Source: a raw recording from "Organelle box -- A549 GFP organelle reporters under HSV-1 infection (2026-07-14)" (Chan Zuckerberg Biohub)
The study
Live A549 human lung adenocarcinoma cells, each well carrying one GFP-tagged organelle marker, were left uninfected or infected with mCherry-tagged herpes simplex virus 1 at MOI 3 and imaged on a spinning-disk confocal. For this marker there are 17 uninfected fields (wells A6, B6) and 32 infected fields (wells C6, D6).

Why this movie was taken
It is one field of the uninfected control, for comparison with infected wells; it was not chosen for what it shows. Top left: GFP-ATP1B3, a plasma membrane marker, as a maximum projection that may not span the cells' whole depth. Top right: label-free phase reconstructed from brightfield, one plane. Bottom left: the virus's mCherry channel, one plane; no virus was added here. Bottom right: Hoechst (DNA), one plane. Seven frames, at 0, 3, 6, 9, 12, 15 and 18 h after virus was added to the infected wells; 0.351 µm per pixel. Contrast is fixed, fluorescence has gamma 0.7, and bright parts can saturate. Bleaching, drift and focus are uncorrected, and cells can move, divide or detach unseen between frames.

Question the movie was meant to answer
Without virus, what do the ATP1B3 signal, cells and nuclei look like over 18 h, and does anything change?

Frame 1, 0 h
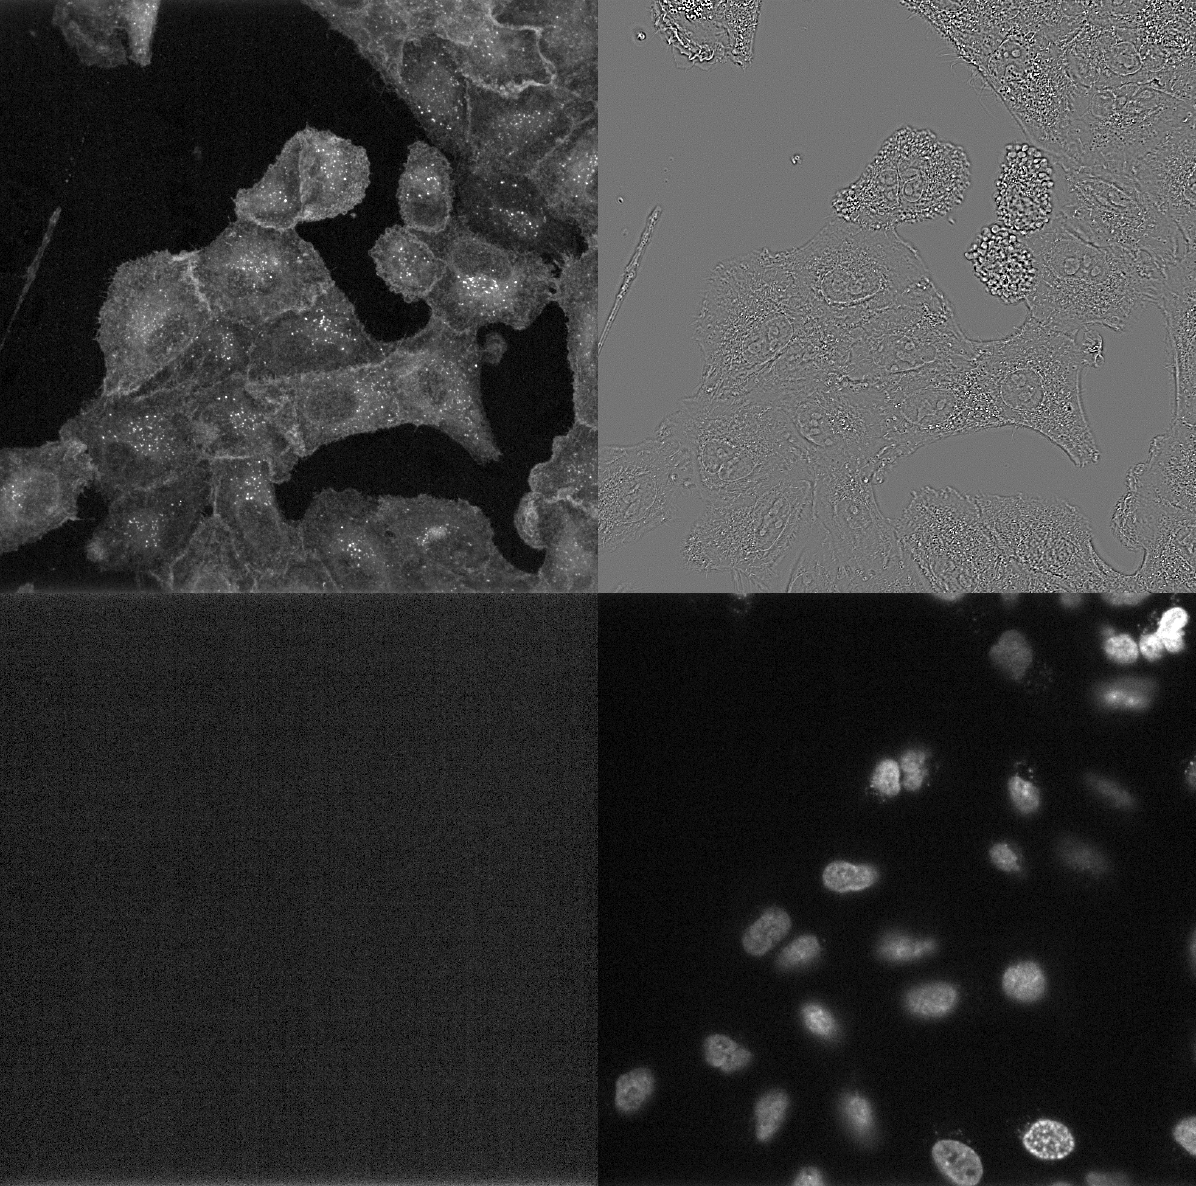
These A549 lung epithelial cells carry GFP on ATP1B3, the β3 subunit of the Na⁺/K⁺-ATPase. In other work, β subunits pair with the catalytic α subunit in the ER and allow it to reach the cell surface, where the pump exports three Na⁺ for every two K⁺ imported, sustaining ion gradients and cell volume. The well received no virus, so it shows how far the marker, cells and nuclei change through growth, crowding and imaging alone; the mCherry channel holds only background.

At 0 h the cells form spread, adherent islands with open substrate between them. ATP1B3 covers their surfaces, outlines fine spikes at free edges and strengthens along some cell contacts, where two membranes meet or fold. Each cell also holds ATP1B3 puncta, often clustered near the nucleus, probably endosomes, lysosomes or Golgi-derived carriers; the projection cannot separate these from surface spots.

Most nuclei are oval with interphase-like chromatin, though some lie out of the focal plane. One near the lower edge has coarsely speckled DNA, possibly early prophase. The culture is not uniformly healthy: two compact cells are densely granular with small nuclei, suggesting stress or early death, and a cluster of very bright, lobed nuclei may be condensed or abnormal. Neither can be attributed to infection.

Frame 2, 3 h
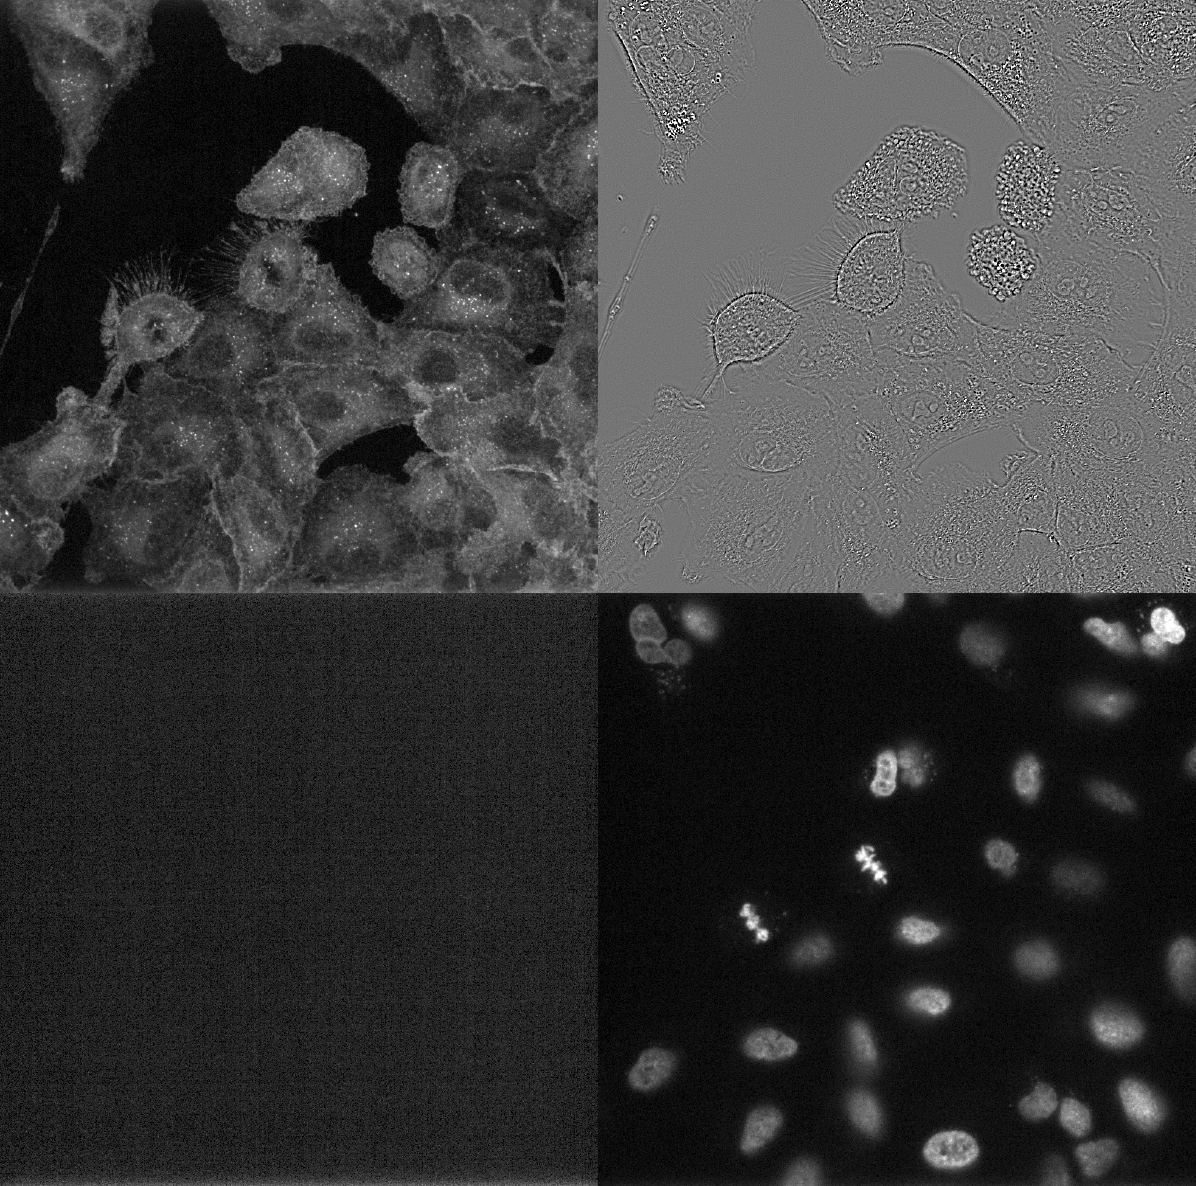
Two cells at the island's free edge have entered mitosis, so the uninfected culture is actively cycling. Their nuclei, interphase-like at 0 h, are now compact, bright, irregular chromosome bars, consistent with prometaphase or metaphase, and the flat cells have rounded up. ATP1B3 marks the cell bodies and the fine retraction fibres left along their former margins, while the chromosomes occupy a zone that largely excludes the marker. In other adherent cells, focal adhesions disassemble and cortical actomyosin tension and osmotic pressure drive rounding, while retraction fibres keep the cell loosely attached (PMC7423972).

Neighbouring cells have spread or migrated, narrowing the lower gap. Others have advanced from the upper left, among them one with a three-part nucleus, probably multinucleate. The speckled nucleus is gone; two smaller nuclei nearby may be its daughters, but division was not seen. The two granular cells remain attached with intact nuclei, weakening the earlier suggestion of early death. ATP1B3 puncta now carry over a quarter less of the cells' signal, while mean ATP1B3 brightness has fallen only about 7%. Uniform bleaching alone would not do this; trafficking or a slight loss of focus could. The mCherry channel stays at background.

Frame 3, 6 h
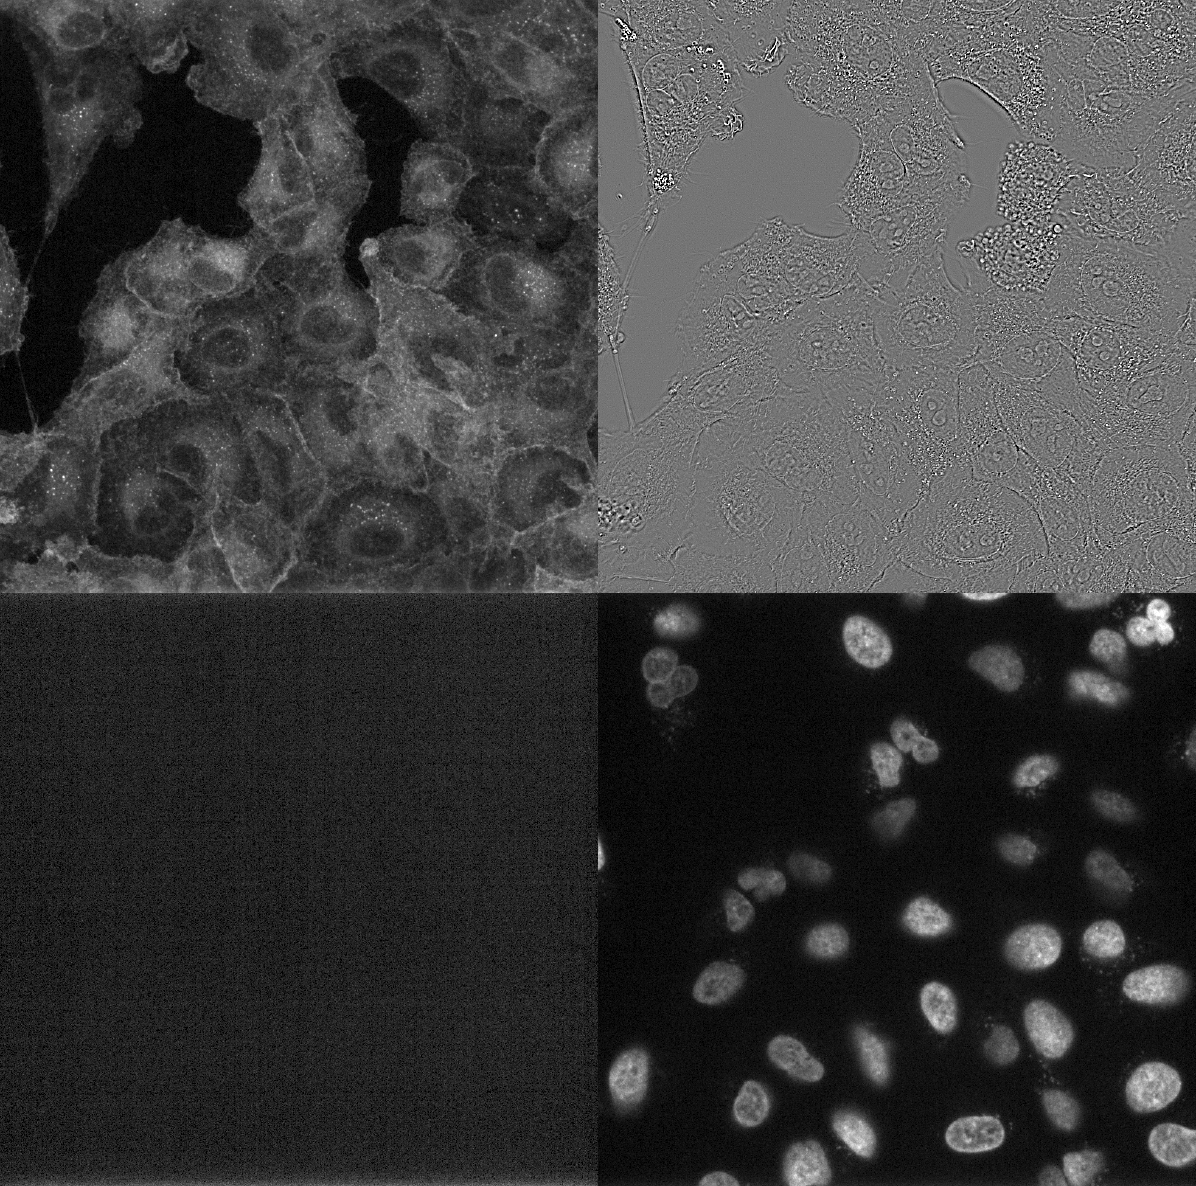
The two mitotic cells have left mitosis and respread, so division in this uninfected well appears to proceed normally, at least to exit. Their condensed plates are gone. Smaller, dimmer nuclei with decondensed chromatin lie in both places, and flat, ATP1B3-covered cells have replaced the rounded bodies and their retraction fibres. These nuclei are probably daughters, but anaphase and cytokinesis fell between frames and I cannot pair them; one is lobed, possibly from imperfect segregation or overlap.

The upper sheet and the compact pair of cells at the gap's edge, separated by an ATP1B3-lined seam at 0 h, have spread and met the lower island, bridging the open substrate. Cell migration probably contributes more than proliferation over 3 h. The two granular cells have only begun to spread against their neighbours and are still coarsely granular, but their nuclei are intact, arguing further against early death; their granules may be lipid droplets or vacuoles. The very bright lobed cluster also persists without obvious fragmentation, favouring abnormal or multinucleate cells over apoptosis.

ATP1B3 still marks surfaces and contacts. Its puncta are dimmer again, leaving the diffuse perinuclear signal easier to see, and nuclei look sharper, perhaps from focus. mCherry remains background.

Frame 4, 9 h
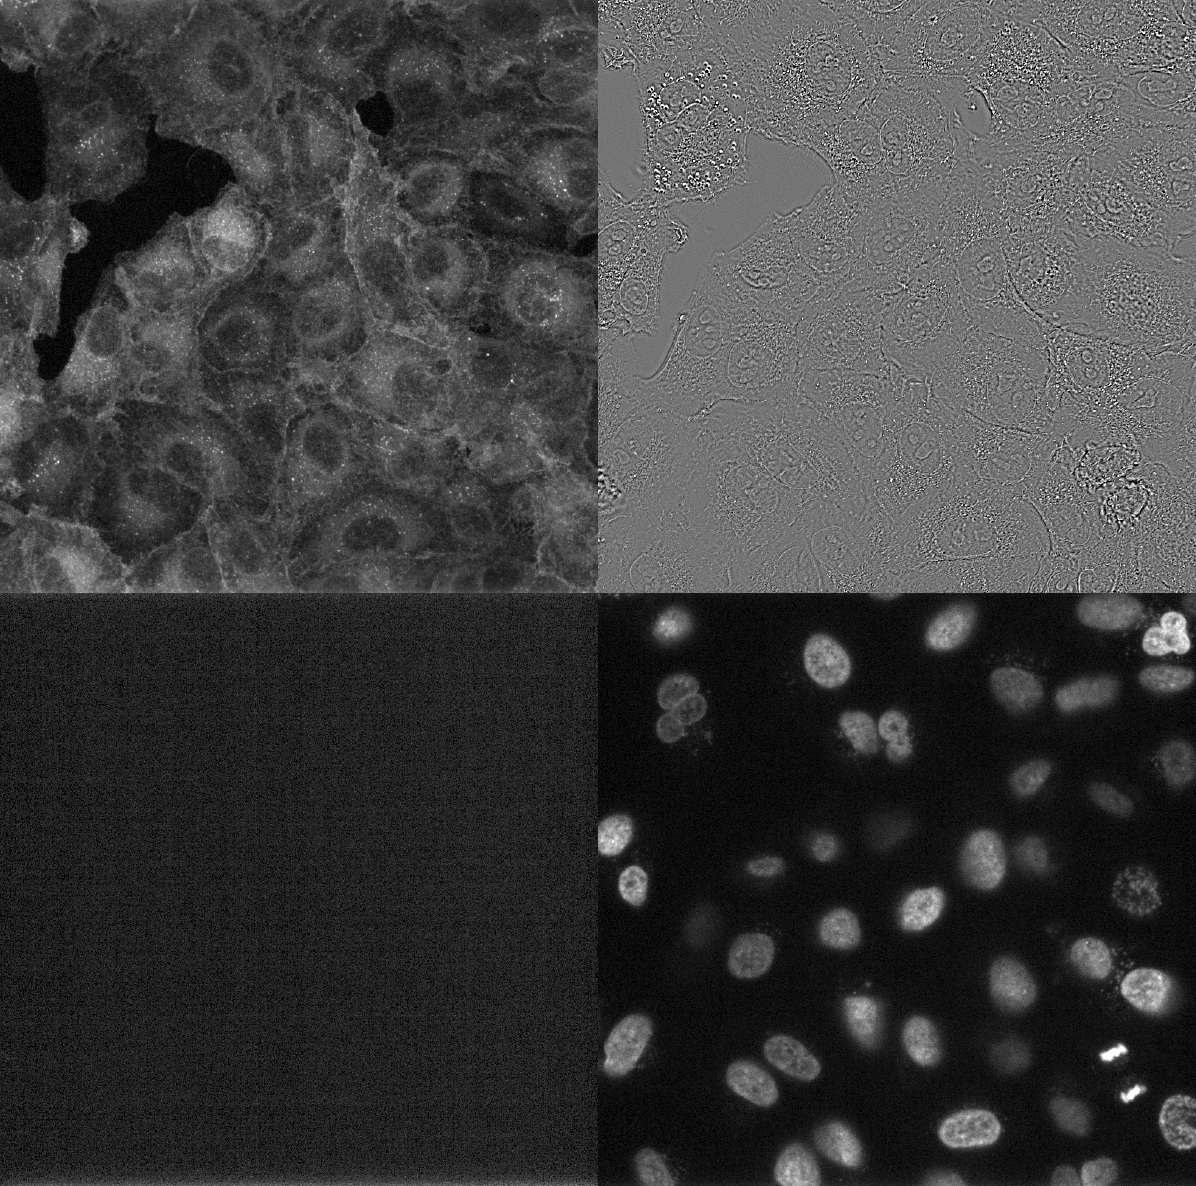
The uninfected cells are still cycling: one cell near the right-hand edge of the field has reached late anaphase or telophase. Two compact, parallel chromosome plates lie about 16 µm apart inside paired, rounded, rough-surfaced halves, so spindle elongation has probably carried the sister sets apart while the cortex constricts; completed abscission cannot be seen. Above it, another nucleus now has coarsely clumped chromatin, consistent with prophase, and one at the edge may be similar. ATP1B3 puncta ring the likely prophase nucleus.

The sheet has also spread over most of the remaining substrate, covering about 94% of the field and leaving a small hole where the right-hand gap was and a narrower gap on the left. Migration and flattening probably account for most of this. The two granular cells have now clearly flattened, with finer granules and intact nuclei, which argues against death.

The bright lobed nuclear cluster persists. ATP1B3 keeps its surface, contact and punctate pattern, and mCherry stays at background.

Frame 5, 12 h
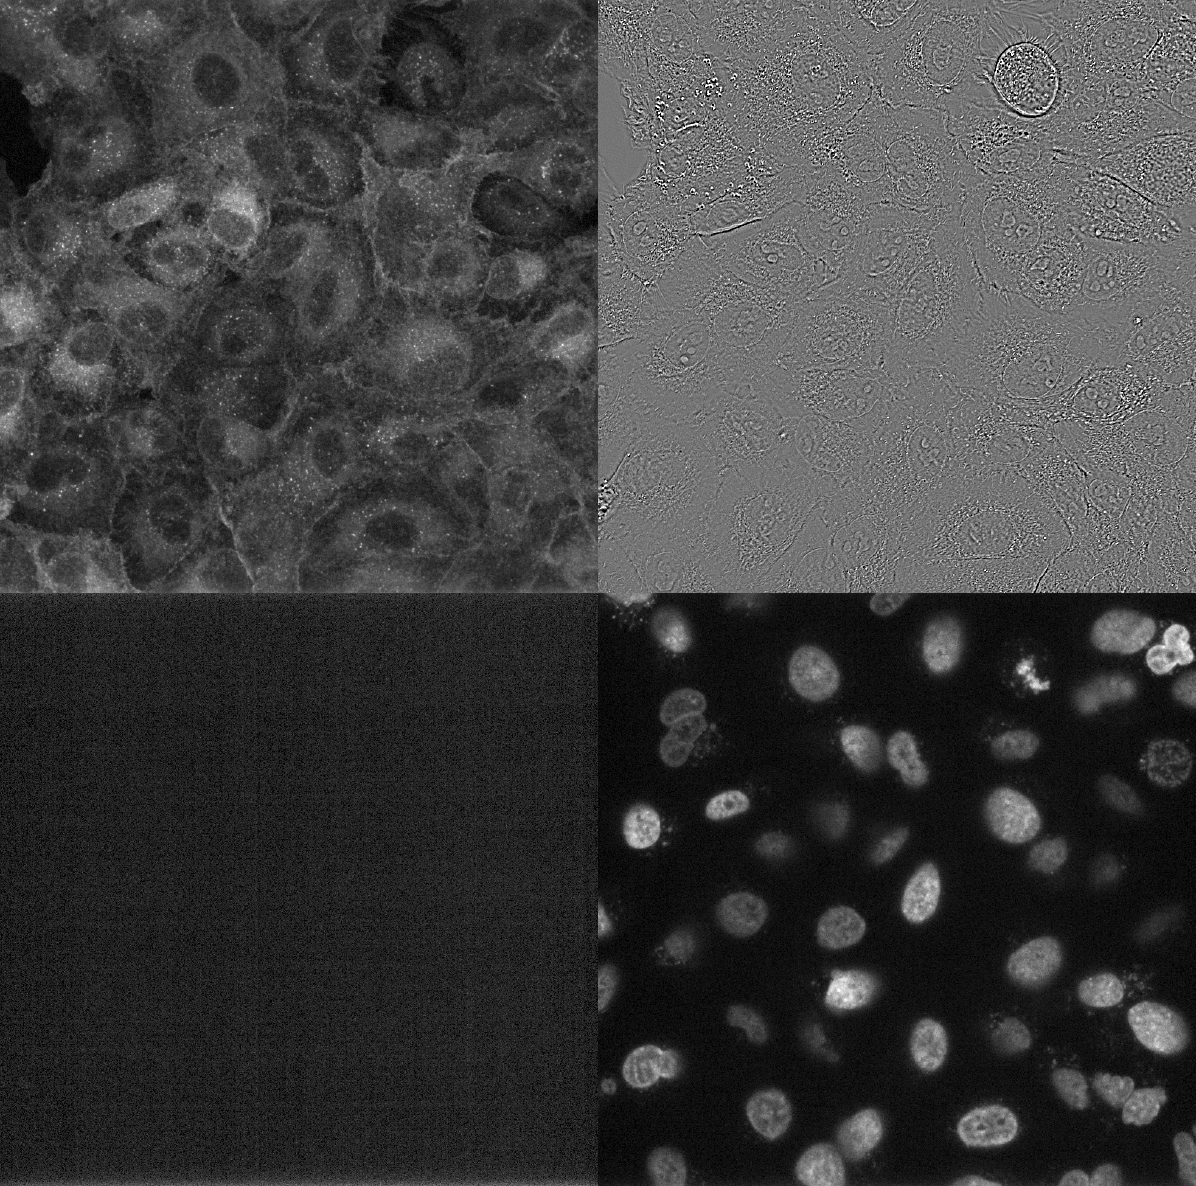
The uninfected cells keep cycling while the sheet closes. The late-anaphase or telophase pair has probably finished nuclear division: its compact plates are gone, two adjacent small, lobed nuclei with decondensed chromatin lie close by, and the rounded halves have flattened. Membranes probably reformed around the chromosomes before the cells respread, though abscission remains unseen; the condensed nucleus at the field's edge has also gone and could instead have produced this pair. A cell in the upper right of the sheet has now rounded up, with retraction fibres and an irregular, bright chromosome mass suggesting prometaphase; mitotic entry therefore continues within the crowded layer.

The earlier likely prophase nucleus is gone. Two faint nuclei nearby, in cells with one-sided ATP1B3 patches, could be its daughters, but division was missed. Another nucleus near the right edge is now coarsely clumped, perhaps prophase.

Cells have closed the right-hand hole and most of the left gap, probably mainly by spreading and migration. Hoechst puncta beside several nuclei look more conspicuous, perhaps dye in lysosomes. ATP1B3 retains its surface and punctate pattern; mCherry remains background.

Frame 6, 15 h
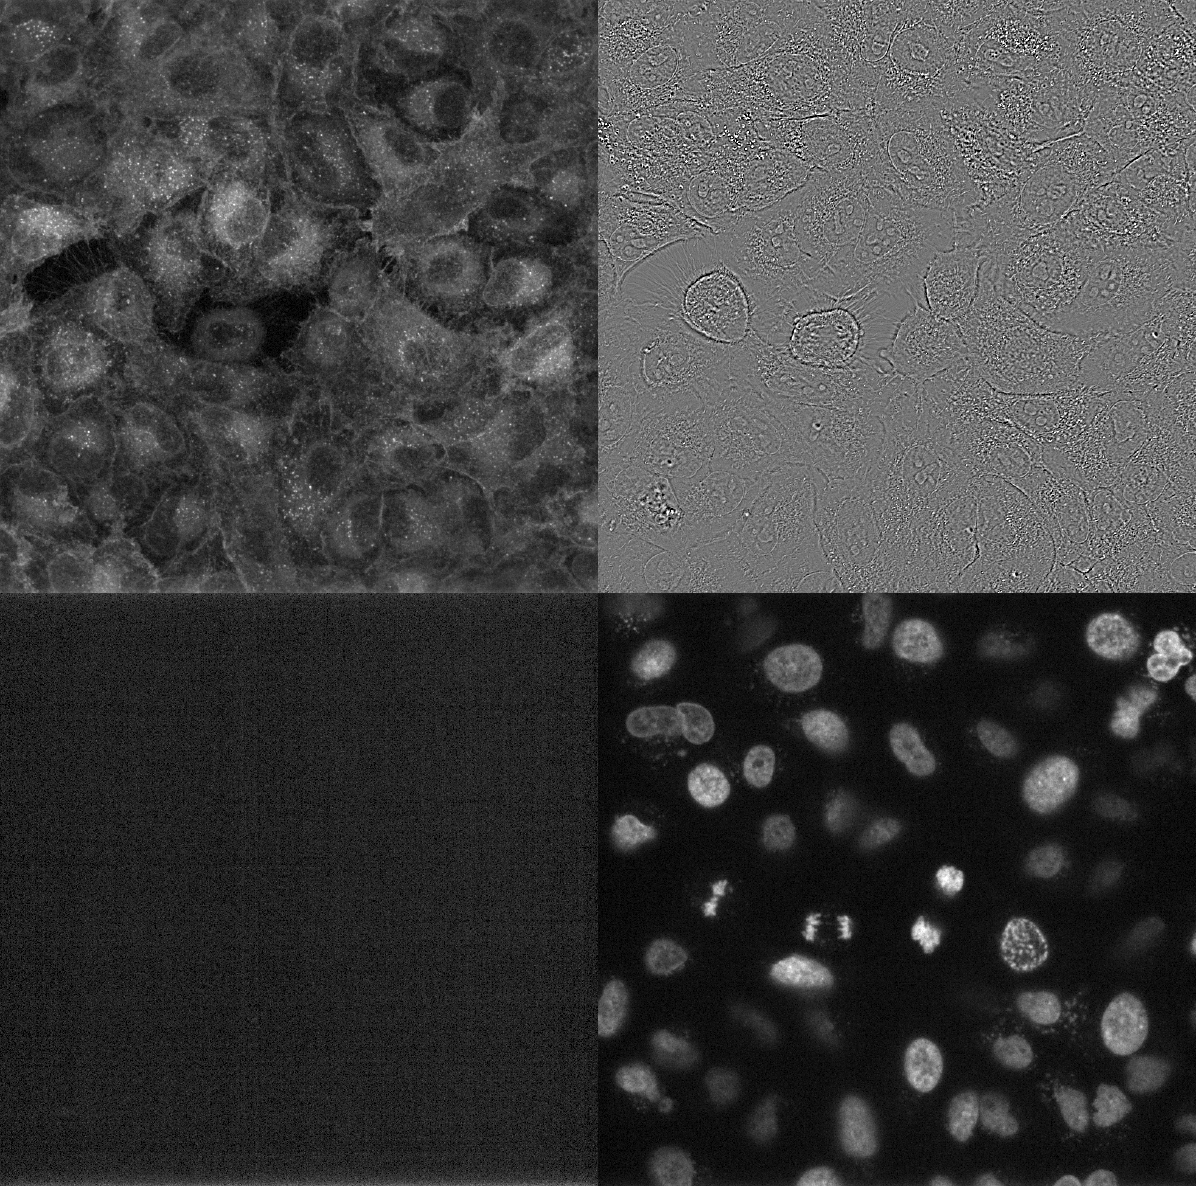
Mitosis is more frequent now than in any earlier frame: four neighbouring cells in the middle of the sheet show successive stages of division without virus. One nucleus has condensed into coarse threads within a still-round outline, as in prophase. A rounded cell holds a narrow chromosome bar, near metaphase. Another is in anaphase, its plates about 12 µm apart, with thin Hoechst strands between them that could be trailing arms or bridges. A compact pair, about 21 µm apart in flattening bodies, is probably telophase daughters. Interphase-like nuclei occupied this area at 12 h, so several cells condensed and progressed within 3 h; their clustering may be chance or shared lineage.

The metaphase and anaphase cells have retracted, reopening gaps crossed by fibres, although the old left gap has closed. The 12 h prometaphase cell is no longer rounded, but its division was missed.

Near the lower left, a densely granular cell with an irregular nucleus and small Hoechst-positive fragment may be stressed. ATP1B3 keeps its pattern; mCherry stays at background.

